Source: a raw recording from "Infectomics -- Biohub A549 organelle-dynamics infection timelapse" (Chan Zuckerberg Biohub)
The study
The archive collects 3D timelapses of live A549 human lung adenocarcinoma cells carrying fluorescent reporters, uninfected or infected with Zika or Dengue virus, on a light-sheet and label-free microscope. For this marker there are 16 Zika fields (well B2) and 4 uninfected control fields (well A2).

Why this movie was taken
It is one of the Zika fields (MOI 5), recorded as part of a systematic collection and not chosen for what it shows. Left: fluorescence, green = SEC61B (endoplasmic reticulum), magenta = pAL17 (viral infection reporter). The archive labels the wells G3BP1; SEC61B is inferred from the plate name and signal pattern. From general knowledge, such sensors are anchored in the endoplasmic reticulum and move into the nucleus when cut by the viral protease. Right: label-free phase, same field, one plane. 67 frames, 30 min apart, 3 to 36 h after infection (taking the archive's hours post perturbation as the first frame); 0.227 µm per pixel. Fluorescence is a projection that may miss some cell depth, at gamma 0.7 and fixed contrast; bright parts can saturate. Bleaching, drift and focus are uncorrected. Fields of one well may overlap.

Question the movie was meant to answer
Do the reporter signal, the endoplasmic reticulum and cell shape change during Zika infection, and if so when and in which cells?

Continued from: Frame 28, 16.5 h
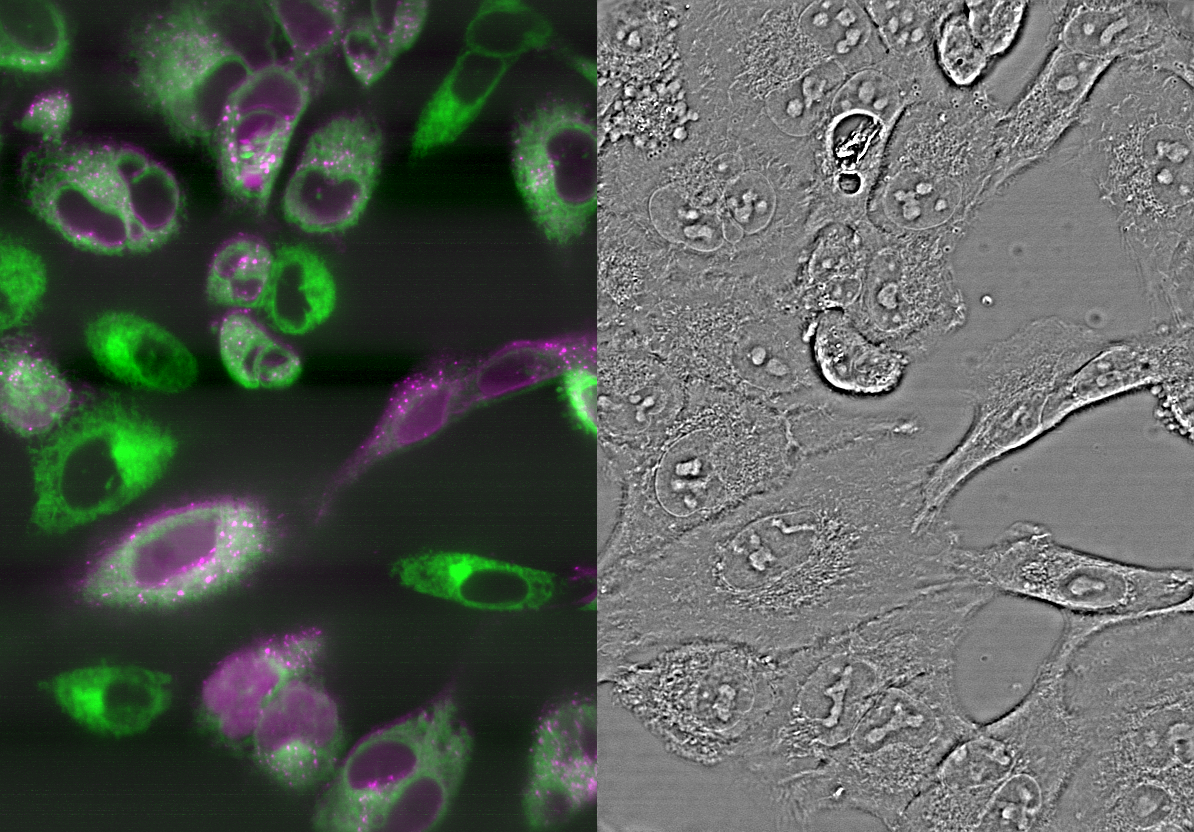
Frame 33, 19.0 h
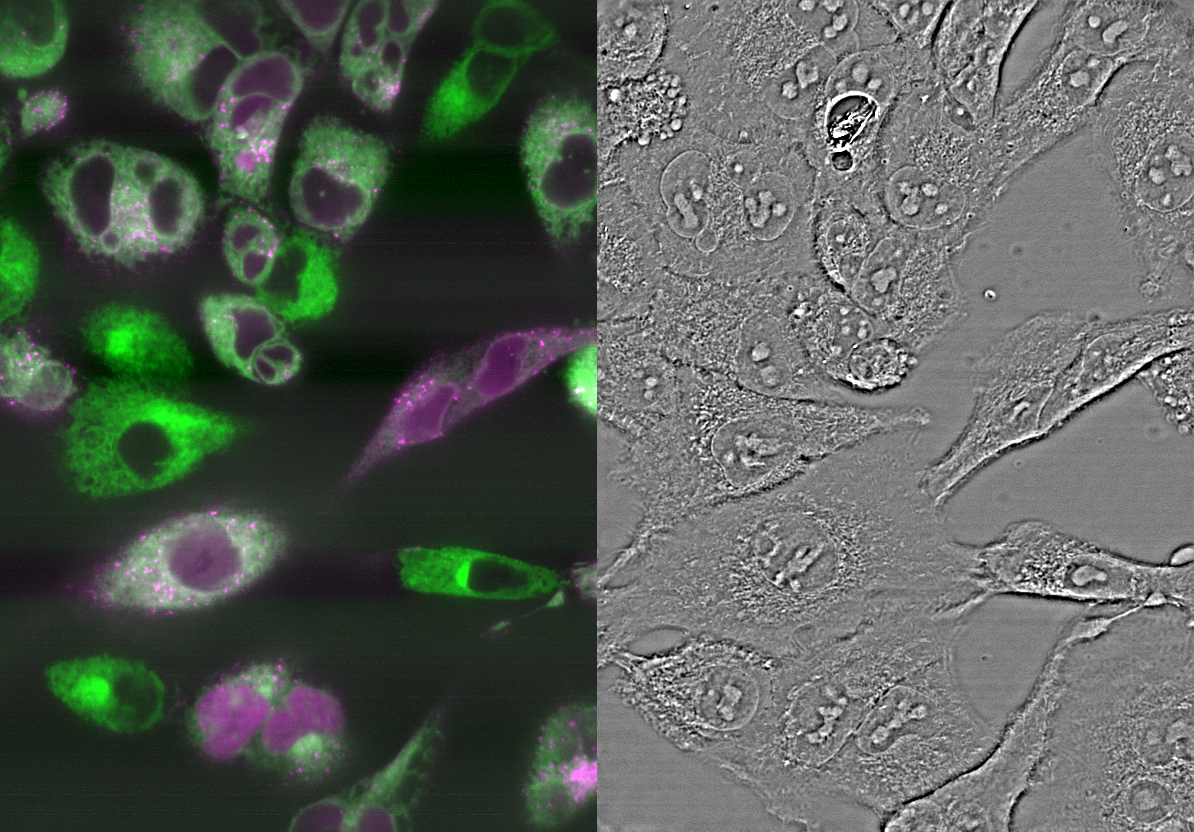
The cells recover from abnormal mitosis while the ER changes continue. The crescent-shaped probable daughter flattens by about 18 h but keeps one large nuclear profile beside a partitioned cluster, and the spreading cell from the edge division also has several profiles. SEC61B-rimmed compartments lasting this long support missegregation over a passing fold. Sensor stays low in their nuclei, so protease activity is not the obvious cause.

The two weakly labelled neighbours remain the best protease candidates. Their nuclear sensor keeps climbing, by roughly 15-30% since 16.5 h, while the large sensor-rich cell's nucleus does not gain, so general brightening cannot explain it. SEC61B condenses meanwhile into clumps beside and between their nuclei. In the narrow cell, the SEC61B patch sharpens into a band against one end of the nucleus, and another sensor-poor cell forms a similar clump. Replication-linked ER is plausible, but sensor cannot confirm it there.

The spindle cell's daughters shorten and their nuclei brighten modestly, perhaps from thickening or early cleavage. The large sensor-rich cell's nucleus rounds.

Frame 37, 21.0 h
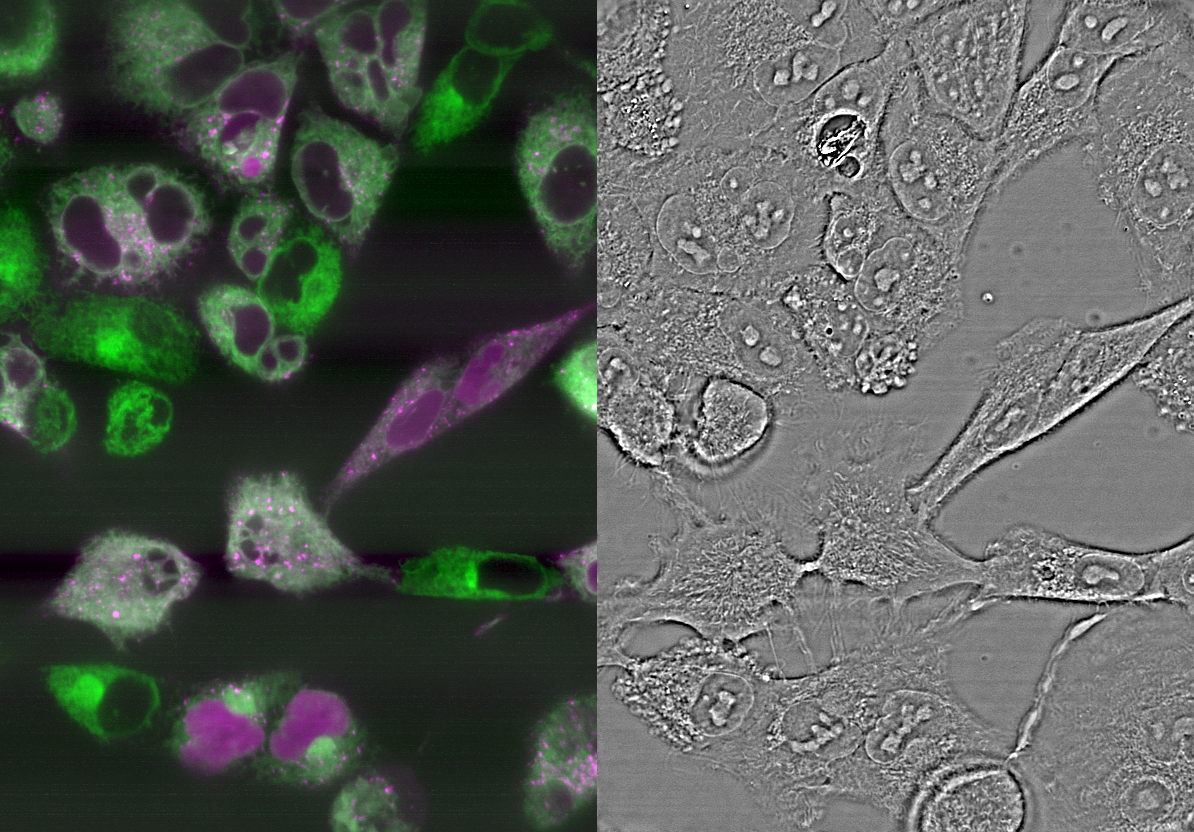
Two cells divide at about the same time, so mitosis is still possible at 21 h in this Zika field. The large sensor-rich cell loses its nuclear sensor pool and smooth envelope by 20 h, leaving a ragged SEC61B-poor space that is probably chromosomes. It draws in on retraction fibres without fully rounding, and by 21 h is two daughters joined by a thin bridge. Each holds several small, dark compartments, which could be early reassembling envelopes or missegregation. Sensor has not yet refilled them, so its loss reflects mitotic mixing.

The pointed, sensor-poor cell rounds by 20 h and gives two probable daughters by 21 h. Its dense SEC61B patch lasts into rounding, then is no longer obvious, so such patches need not be fixed replication sites. A cell at the field's edge retracts its long process and stays round from about 20 h, probably in mitosis.

The two protease candidates keep high nuclear sensor and SEC61B clumps even as their nuclei move apart, so close packing no longer explains the signal. The spindle cell's daughters show no further gain.

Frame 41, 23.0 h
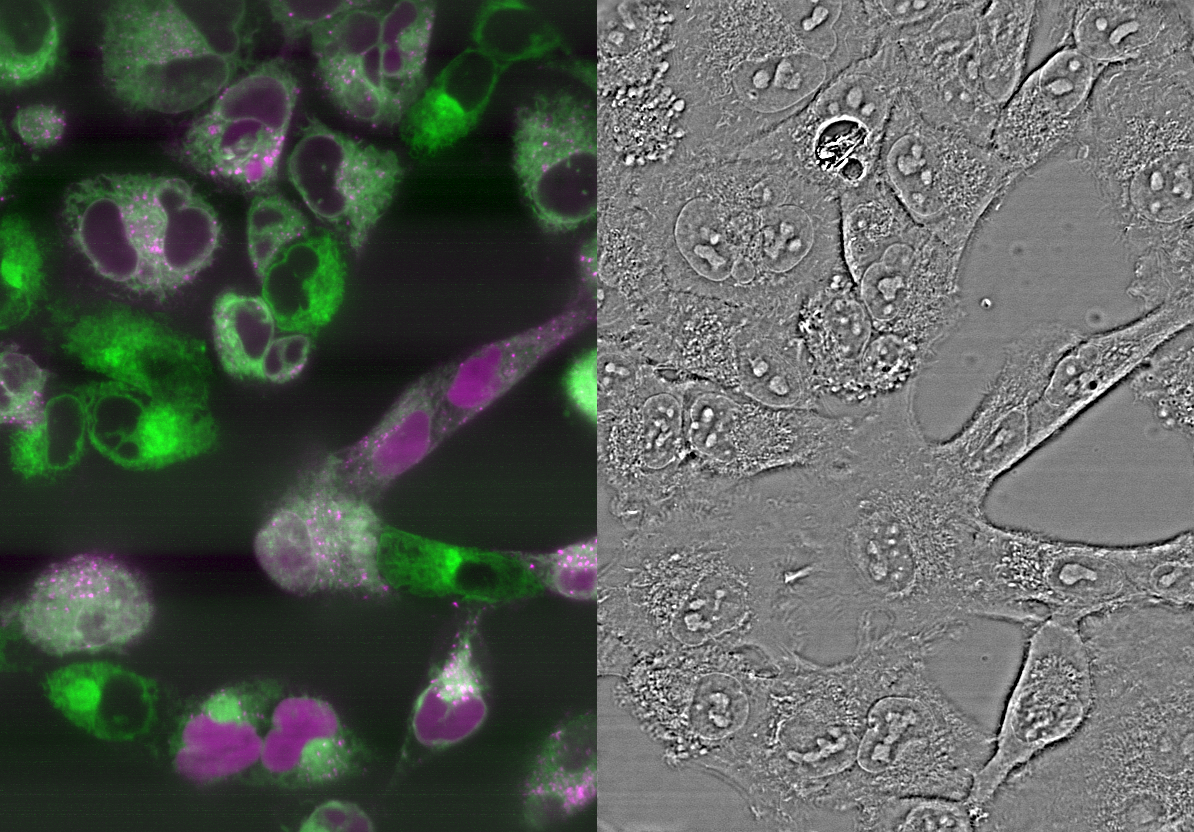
Three mitoses now resolve into interphase, so much of the nuclear change is envelope rebuilding. In the large sensor-rich cell's daughters, the small SEC61B-lined compartments give way within about 30 min to larger nuclei that regain sensor, and nucleoli reappear in phase. Most were therefore probably reassembling envelopes, although one daughter stays partitioned for longer. Nuclear sensor does not clearly exceed the cytoplasm, which fits refilling better than cleavage.

One of the sensor-poor daughters rebuilds a dense juxtanuclear SEC61B mass by 22 h, while its sister shows little, so this ER organisation can return within about an hour of division. Replication membranes or post-mitotic ER clustering could explain it.

The rounded edge cell blebs at 21.5 h and probably divides: one body spreads along its old process while another remains at the edge. The migrating one has a cleft nucleus whose sensor by 22.5-23 h is about 1.6 times that in its mother's nuclei, with ER and puncta gathered beside it, making it a new but early protease candidate. The spindle cell's daughters join too: after hours at about half their mother's level, both nuclei brighten by nearly half from 22 to 23 h, with no mitosis to refill them. The two established candidates hold steady.

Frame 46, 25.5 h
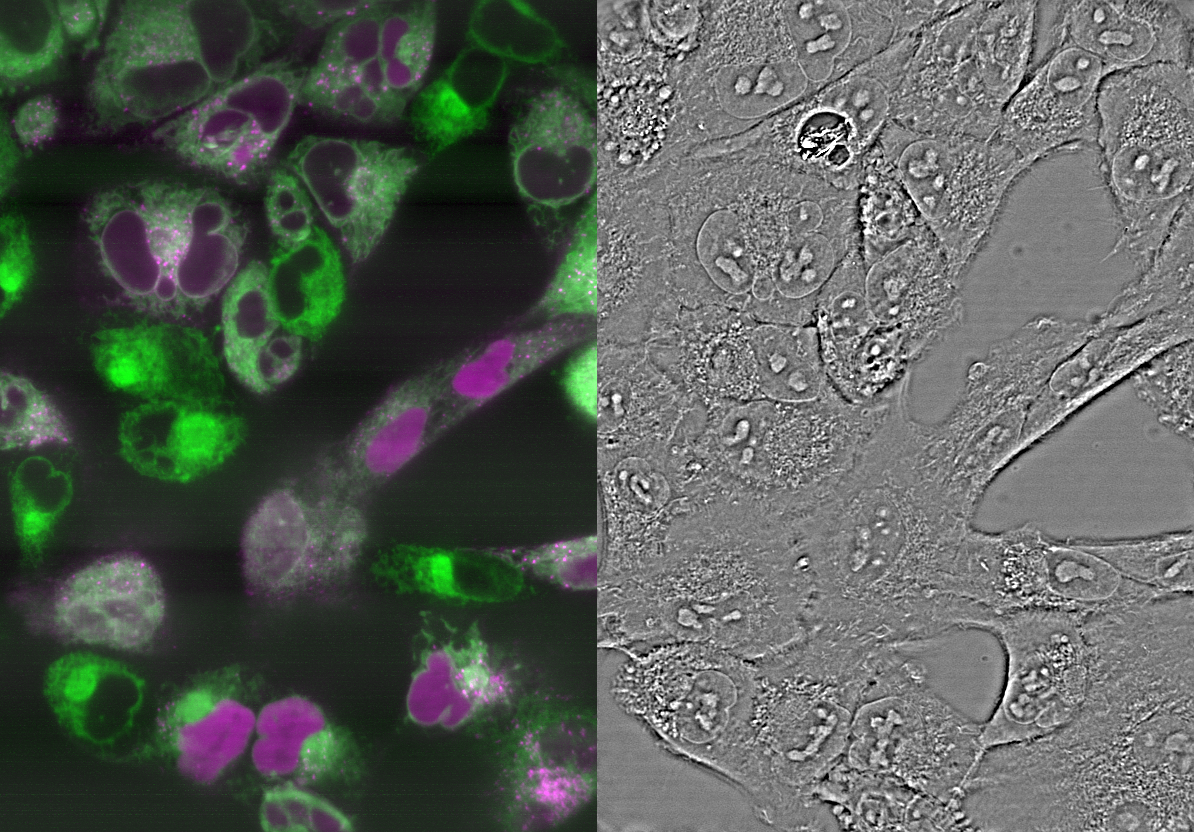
The migrating cell from the edge division becomes a strong protease candidate. Sensor in its cleft nucleus climbs steadily, by about 30% from 23 to 25.5 h, while the cell broadens and its thick phase edges soften. A thickening body would not explain this, and refilling after mitosis stopped near the cytoplasmic level in the large sensor-rich cell's daughters, so NS2B-NS3 cleavage is now more likely. Its ER gathers beside the nucleus and sends out ragged strands. The spindle daughters' nuclei also gain until about 23.5 h and then hold, now well above a dimming cytoplasm. They are still near their mother's starting level, but the rise is their own and not only contrast, so they count as candidates too. The two established candidates hold steady.

ER clustering spreads among sensor-poor cells: one beside the dense-mass daughter condenses diffuse SEC61B into a clump by 24.5 h, and another, probably her sister, moves away and gathers SEC61B at one pole. This resembles the ER of the candidates, but infection cannot be confirmed there. The multinucleate cell's nuclei stay low in sensor despite ER packed between them, so clustering alone does not report protease.

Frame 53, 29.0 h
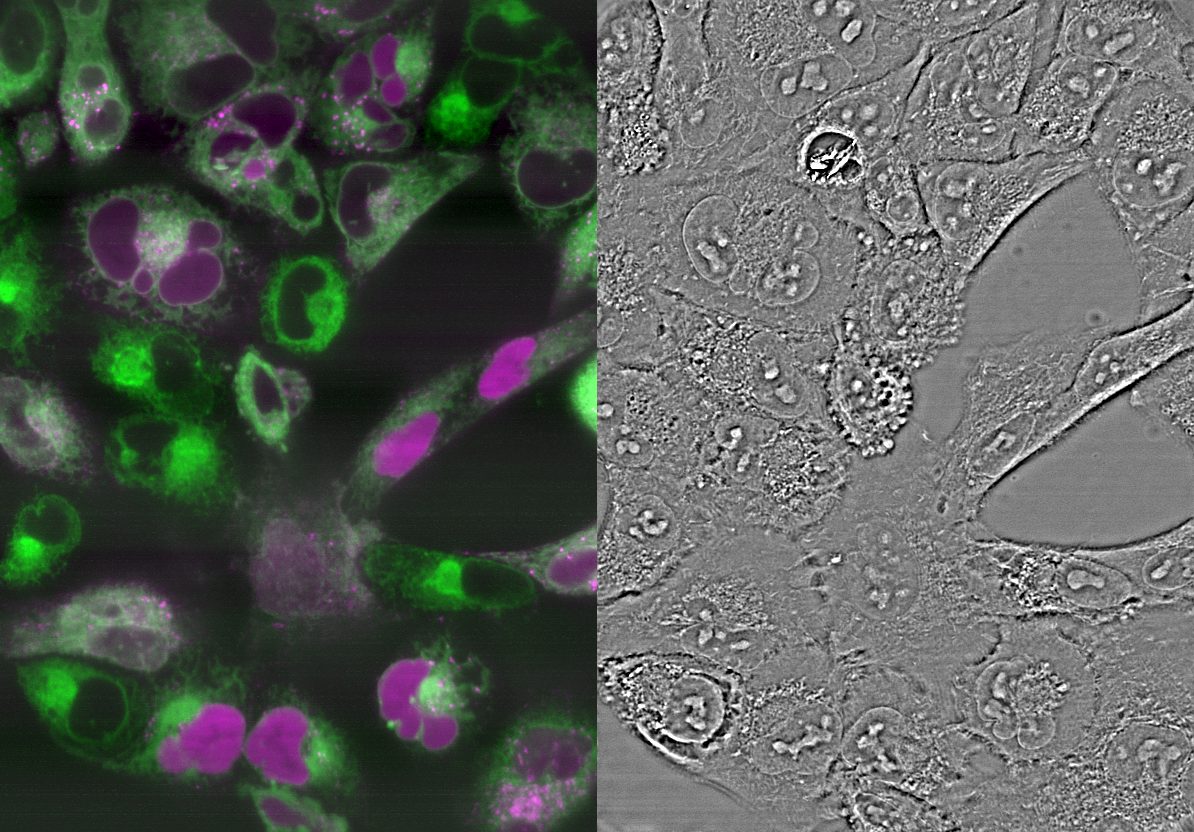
The multinucleate cell becomes the next protease candidate. Its nuclei, low in sensor at 25.5 h, brighten gradually from about 27 h while its SEC61B stays packed between them. Its outline barely changes and no mitosis intervenes, so NS2B-NS3 cleavage fits better than thickening or refilling. I used this cell at 25.5 h to separate ER clustering from protease; clustering may instead have preceded detectable cleavage here. In the upper cluster, two touching cells with partitioned nuclei gain nuclear sensor too, strongly in the one with an ER mass and modestly in its punctate neighbour. The spindle daughters' nuclei resume their rise, by about a third.

The migrating cell's nuclear signal also keeps growing as it spreads across the adjoining gap, its nucleus separating into lobes around the ER mass. The ER-bright cell below the cluster gathers SEC61B into a mass indenting its nucleus by 28.5 h, perhaps replication-linked.

The crescent-shaped daughter of the punctate cell narrows and develops a beaded, blebbing, vacuolated edge in phase without nuclear gain, suggesting injury that may follow its abnormal mitosis. A sensor-poor cell with dense ER beside the lower pair also draws in, leaving a thick rim in phase around its nucleus. One large sensor-rich daughter loses SEC61B definition, but its nucleoli persist in phase, so flattening or focus is likelier than mitosis.

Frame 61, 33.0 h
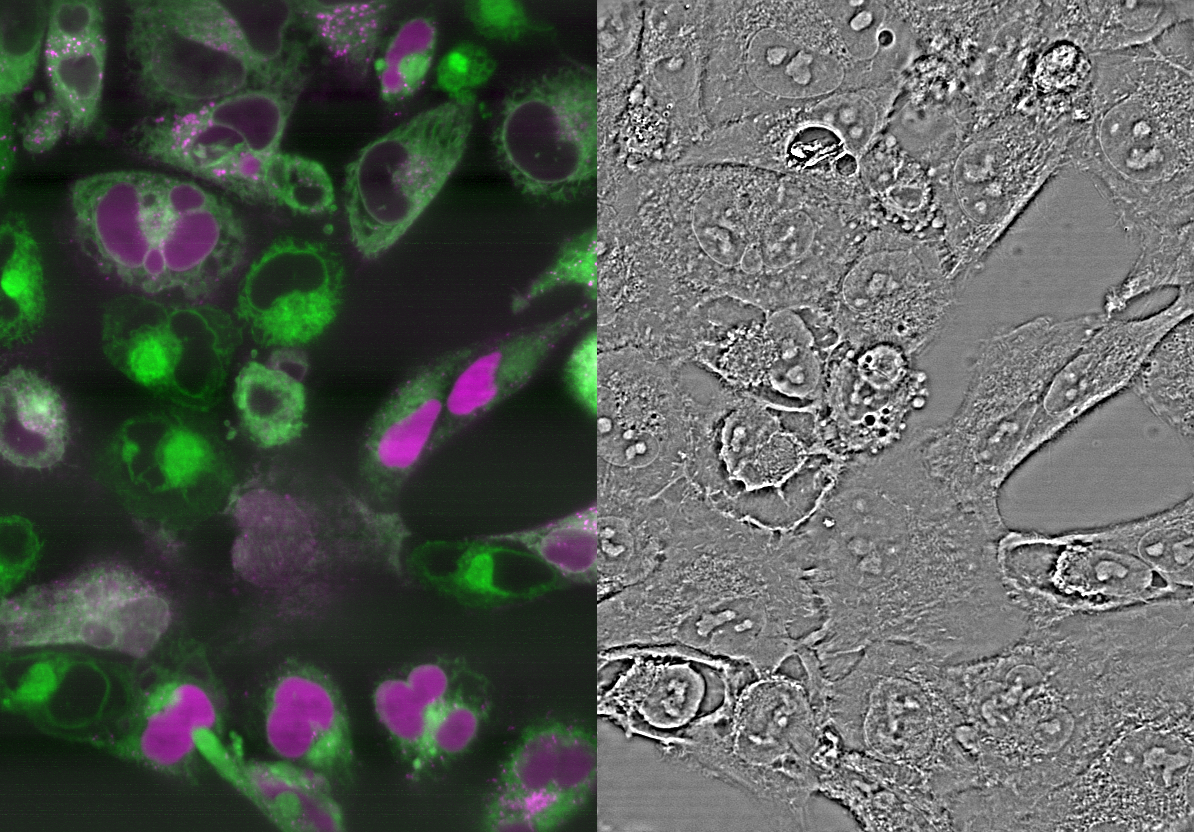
Cell injury and death become prominent, but not in the cells with the strongest nuclear sensor. In the upper cluster, the punctate cell with partitioned nuclei collapses into a grape-like mass of blebs by 29.5 h. Its nuclei had gained only modestly in sensor, and its brighter neighbour, with a dense ER mass, stays intact. The collapsed cell leaves mainly sensor puncta with little SEC61B and does not respread, which fits apoptosis. Nearby, a sensor-poor cell with clumped ER shrinks into a compact, rough-surfaced body by 31.5 h and stays that way, so it is probably dying too, though mitosis is not excluded.

Two neighbouring sensor-poor cells with dense ER masses pull in their edges from 30.5 h, leaving thick, ragged borders in phase. The punctate cell's narrowed daughter rounds around a smaller nucleus with larger blebs or vacuoles, making injury likelier than simple retraction. Zika could cause this in cells whose sensor is too weak to report it, but light stress or earlier mitotic errors could as well.

The protease candidates mostly survive intact, and nuclear sensor still climbs in the spindle daughters and the multinucleate cell, whose nuclei converge and squeeze the ER between them. The migrating cell's sister, back from the field's edge, begins to gain nuclear sensor from about 31 h. Cleavage therefore does not bring prompt death here.

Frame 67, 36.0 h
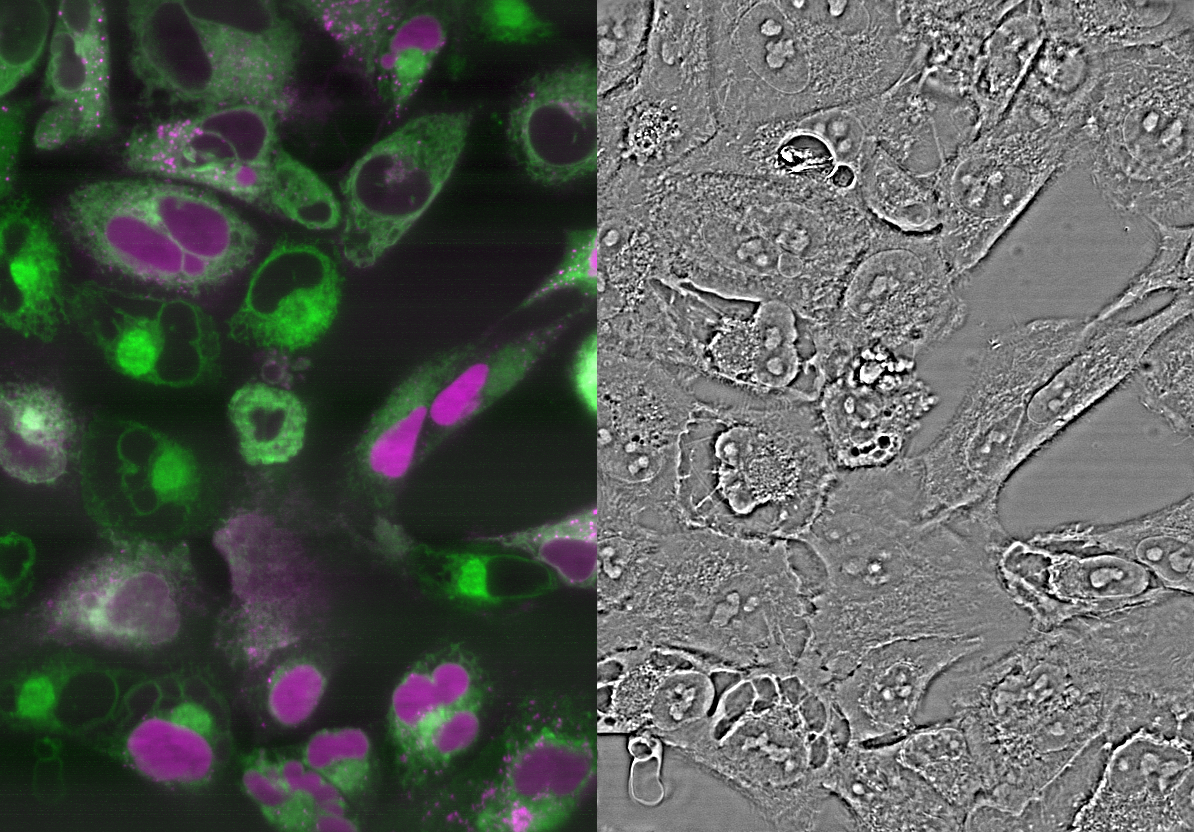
A protease candidate in the lower group divides, so cells with strong nuclear sensor can still complete mitosis. Its sensor floods the cytoplasm by 33.5 h as the envelope opens, the cell rounds, and it splits by about 35 h. By 36 h the sensor has re-entered both daughters' nuclei, far above their cytoplasm and close to the mother's level, unlike the weak refilling in the large sensor-rich cell's daughters. This fits an already cleaved, nuclear-targeted fragment being shared and re-imported.

Beside an adjacent candidate, an arc of large clear vacuoles appears from about 34 h, some apparently bounded by SEC61B, while its nucleus keeps its sensor. Some may belong to the ER-dense neighbour it touches. In other work Zika causes ER-derived vacuolation (PMC6971992); ER pressed around endosomal vacuoles would look similar. A clear bleb also swells at a nearby free edge, suggesting injury.

The compact, probably dying cell in the upper cluster loses its SEC61B signal, supporting death, but the punctate cell's other daughter, small and blebbed at 33 h, smooths and elongates, so blebbing remains reversible. Uninfected fields from this plate show no such arcs of vacuoles and few dense ER masses by 36 h, so infection is the likelier cause, though it is not proven for any one cell.

